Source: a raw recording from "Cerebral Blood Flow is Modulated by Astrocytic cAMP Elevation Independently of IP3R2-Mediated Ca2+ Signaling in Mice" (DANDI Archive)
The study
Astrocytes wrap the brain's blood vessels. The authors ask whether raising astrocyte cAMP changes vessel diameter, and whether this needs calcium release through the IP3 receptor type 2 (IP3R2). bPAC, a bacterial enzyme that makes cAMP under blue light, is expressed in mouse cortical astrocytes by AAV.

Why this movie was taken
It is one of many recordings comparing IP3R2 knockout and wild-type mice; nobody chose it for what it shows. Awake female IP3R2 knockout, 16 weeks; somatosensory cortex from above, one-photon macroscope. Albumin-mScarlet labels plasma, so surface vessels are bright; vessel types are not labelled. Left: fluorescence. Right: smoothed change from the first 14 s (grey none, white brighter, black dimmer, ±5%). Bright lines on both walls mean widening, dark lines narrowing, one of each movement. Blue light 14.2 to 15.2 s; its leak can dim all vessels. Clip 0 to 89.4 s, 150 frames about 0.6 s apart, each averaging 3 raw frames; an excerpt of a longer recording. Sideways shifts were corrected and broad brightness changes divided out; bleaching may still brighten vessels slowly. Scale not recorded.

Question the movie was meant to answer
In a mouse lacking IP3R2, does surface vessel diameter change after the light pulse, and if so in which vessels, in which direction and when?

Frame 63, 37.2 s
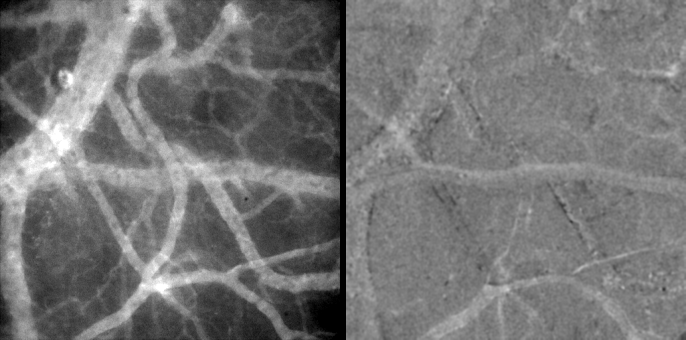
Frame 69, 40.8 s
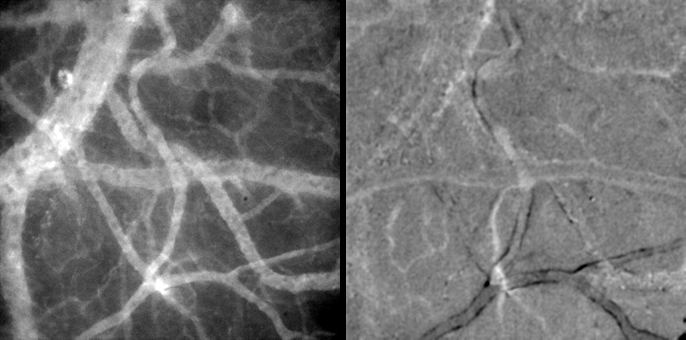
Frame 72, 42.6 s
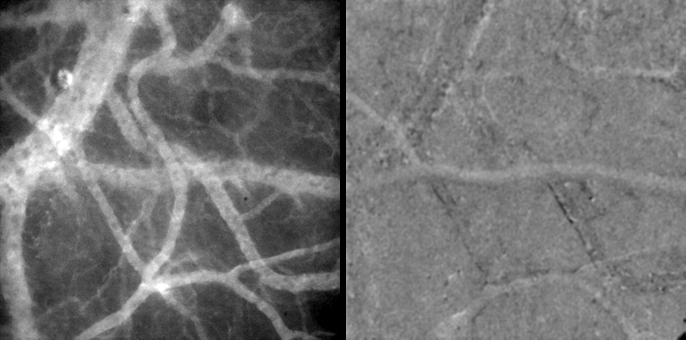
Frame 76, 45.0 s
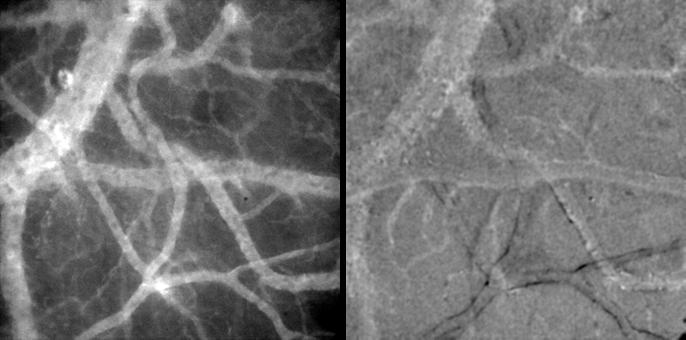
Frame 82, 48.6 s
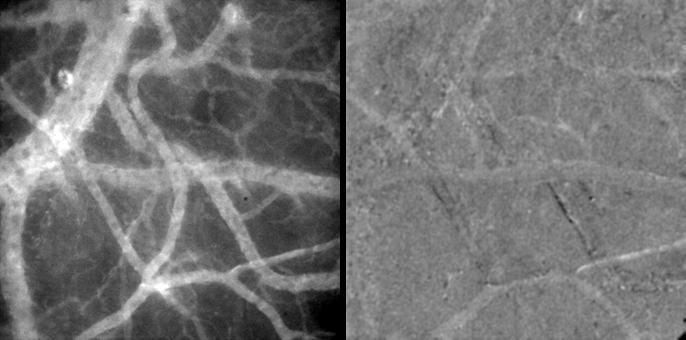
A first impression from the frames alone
Oblique vein's plasma column narrows progressively through both arterial phases. Frames: one wall is dark from about 35 s, the second wall darkens by about 60 to 70 s, and both stay dark at 75.6 s (artery wide) and 89.4 s (artery narrow). The trunk and transverse vein do not narrow in parallel. Inference: venous tone, lower local inflow, or a growing red-cell or cell-free layer at the wall. A slow astrocyte-driven effect on veins would be novel but is unproven here.

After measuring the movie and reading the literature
Surface brain veins slowly narrow in one recording
In one of six recordings, a surface brain vessel that looks like a vein slowly lost about 8 to 10% of its apparent width over a minute while nearby arteries kept pulsing; several neighbouring veins narrowed less, and nothing shows that the light pulse or astrocytes caused it.

This is one recording of six, and the tests that would tie the narrowing to light or to the vessel wall could not be run: there is no unlit control, wall label, flow or behaviour record. One part of the first reading is also wrong: the trunk and transverse vein do narrow, though by less in percentage (about 2-4%).

What is seen is clear for the named vessel, which looks like a vein because it shows little of the strong vasomotion of the arteries. The straight part's half-maximum width fell from 15.9 to 14.3 pixels, both walls moving inward by about 0.8 pixel and four of four sub-segments agreeing; its continuation lost about 8%. A flat-then-linear fit places the onset near 25 and 32 s, about 10-17 s after the light ended. Some segments were already declining slightly before light, so the timing proves little.

It belongs to a wider pattern. Nine of twelve vein-like segments lower in the field decline by more than 4%, against one of eight higher up, where some widen. Narrowing from both walls occurs in nine of 48 segments, from about four vessels. None of five other movies, three knockout and two wild-type, shows the same sustained pattern, although two have isolated drifts of 4-6% and the same-animal movie has few veins.

My first focus tests were faulty and are withdrawn. A corrected search, which recovered a known artificial refocus exactly, could not turn the late profile into the early one by blur, whereas scaling width to 90% fitted much better. The brain nevertheless drifted 0.8 pixel and fine detail sharpened by 3-5%, so a small depth or tilt contribution remains possible.

The main evidence against plain constriction is that total plasma brightness stayed within about 1.5% while the centre brightened. Loss of volume should lower it. A flattened vein becoming rounder, or red cells gathering near the wall, could give this view from above. These are inferences. The short 14 s baseline of the excerpt cannot separate a triggered decline from a longer drift.

The best account is passive or spontaneous venous readjustment, possibly after the arterial response, which a related preparation also saw in controls and ascribed to startle. The nearest paper opened reports fast falls in blood content of large draining veins in locomotion, with constriction shown in one session; what is left here is a single slow, small-vein case. The source paper could not be opened. An astrocyte-driven venous constriction is possible but unlikely on this evidence, about 5%.

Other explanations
1. Red cells or other blood cells moving toward the wall, lumen unchanged: about 22%. For: brighter centre, conserved total signal, beaded dark walls, and pixel losses in the trunk similar to those in thinner veins. Against: the profile is close to uniform scaling; fixed skull texture sliding over vessels could also bead (inference from the speck drift). Cannot be tested without a wall label.
2. Focus, depth or tilt: about 8%. For: 0.8 px drift, sharpness up 3-5%, upper-lower difference. Against: the corrected refocus test with positive control fails to reproduce the profile; arteries in the same field change only -0.6 to -2.8%. A rotation or depth change specific to these vessels is not fully excluded.
3. Active vein constriction driven by astrocyte cAMP: about 5%. For: fitted onset after light. Against: 0 of 5 other lit bPAC movies repeat it, possible pre-light decline, no unlit control.
4. Dural vessel constriction: about 5%. Reported in locomotion (PMC4181491), but the vessel appears to join a tributary and the transverse vein.
5. Bleaching or normalisation alone: about 3%. It can brighten the centre but not readily shift both half-maximum edges by 0.8 px (inference).
The remainder is unassigned.

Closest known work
Nearest opened: PMC11931294 (passages and Discussion). Same: a cortical vein losing apparent width or blood content in awake mice; it shows constriction in one representative session and cites sharp vein constrictions by Zhang et al. Differs: locomotion, large draining veins, seconds, haemoglobin signal. Left as new here: a minute-long gradual decline in a small surface vein, in one movie, cause unknown.
PMC4181491 (opened): dural vessels mostly constrict about 11% in locomotion, pial veins dilate slowly by 6.6%; opposite direction for pial veins.
PMC10487464 (partly opened): same plasma label, thinned skull, awake mice; LED-evoked arteriole dilation also in controls, attributed to startle; no vein result in the passages read.
PMC9191662 (passages only): awake venule flow; no slow narrowing in the passages read.
PMC5290324 (not opened, search abstract only): light alone dilates arterioles in naive mice.

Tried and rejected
Sideways misregistration. Refocus or sharpening: my first fits were invalid because the optimiser stayed at its starting values; the valid rejection is a check. Vein following fast arterial oscillation: correlations at most 0.16 in size for the straight part and -0.31 for the continuation. Simple shrinkage of a uniformly fluorescent cylinder: disfavoured by conserved integrated brightness. My earlier statement that the trunk does not narrow came from a kymograph and is replaced by a check. Two scripts failed on printing and were rerun.
Could not be run: wall-labelled diameter, behaviour, flow speed at 0.6 s per frame, an unlit control, the 1150 raw frames outside the clip.
Processing: averaging 3 frames, resizing and registration cannot readily create a minute-long two-wall inward trend. Projection can, because a change in vein shape or in cell layering looks like narrowing from above. Excerpting can mislead, because a 14 s baseline cannot tell a light-triggered decline from a longer drift.

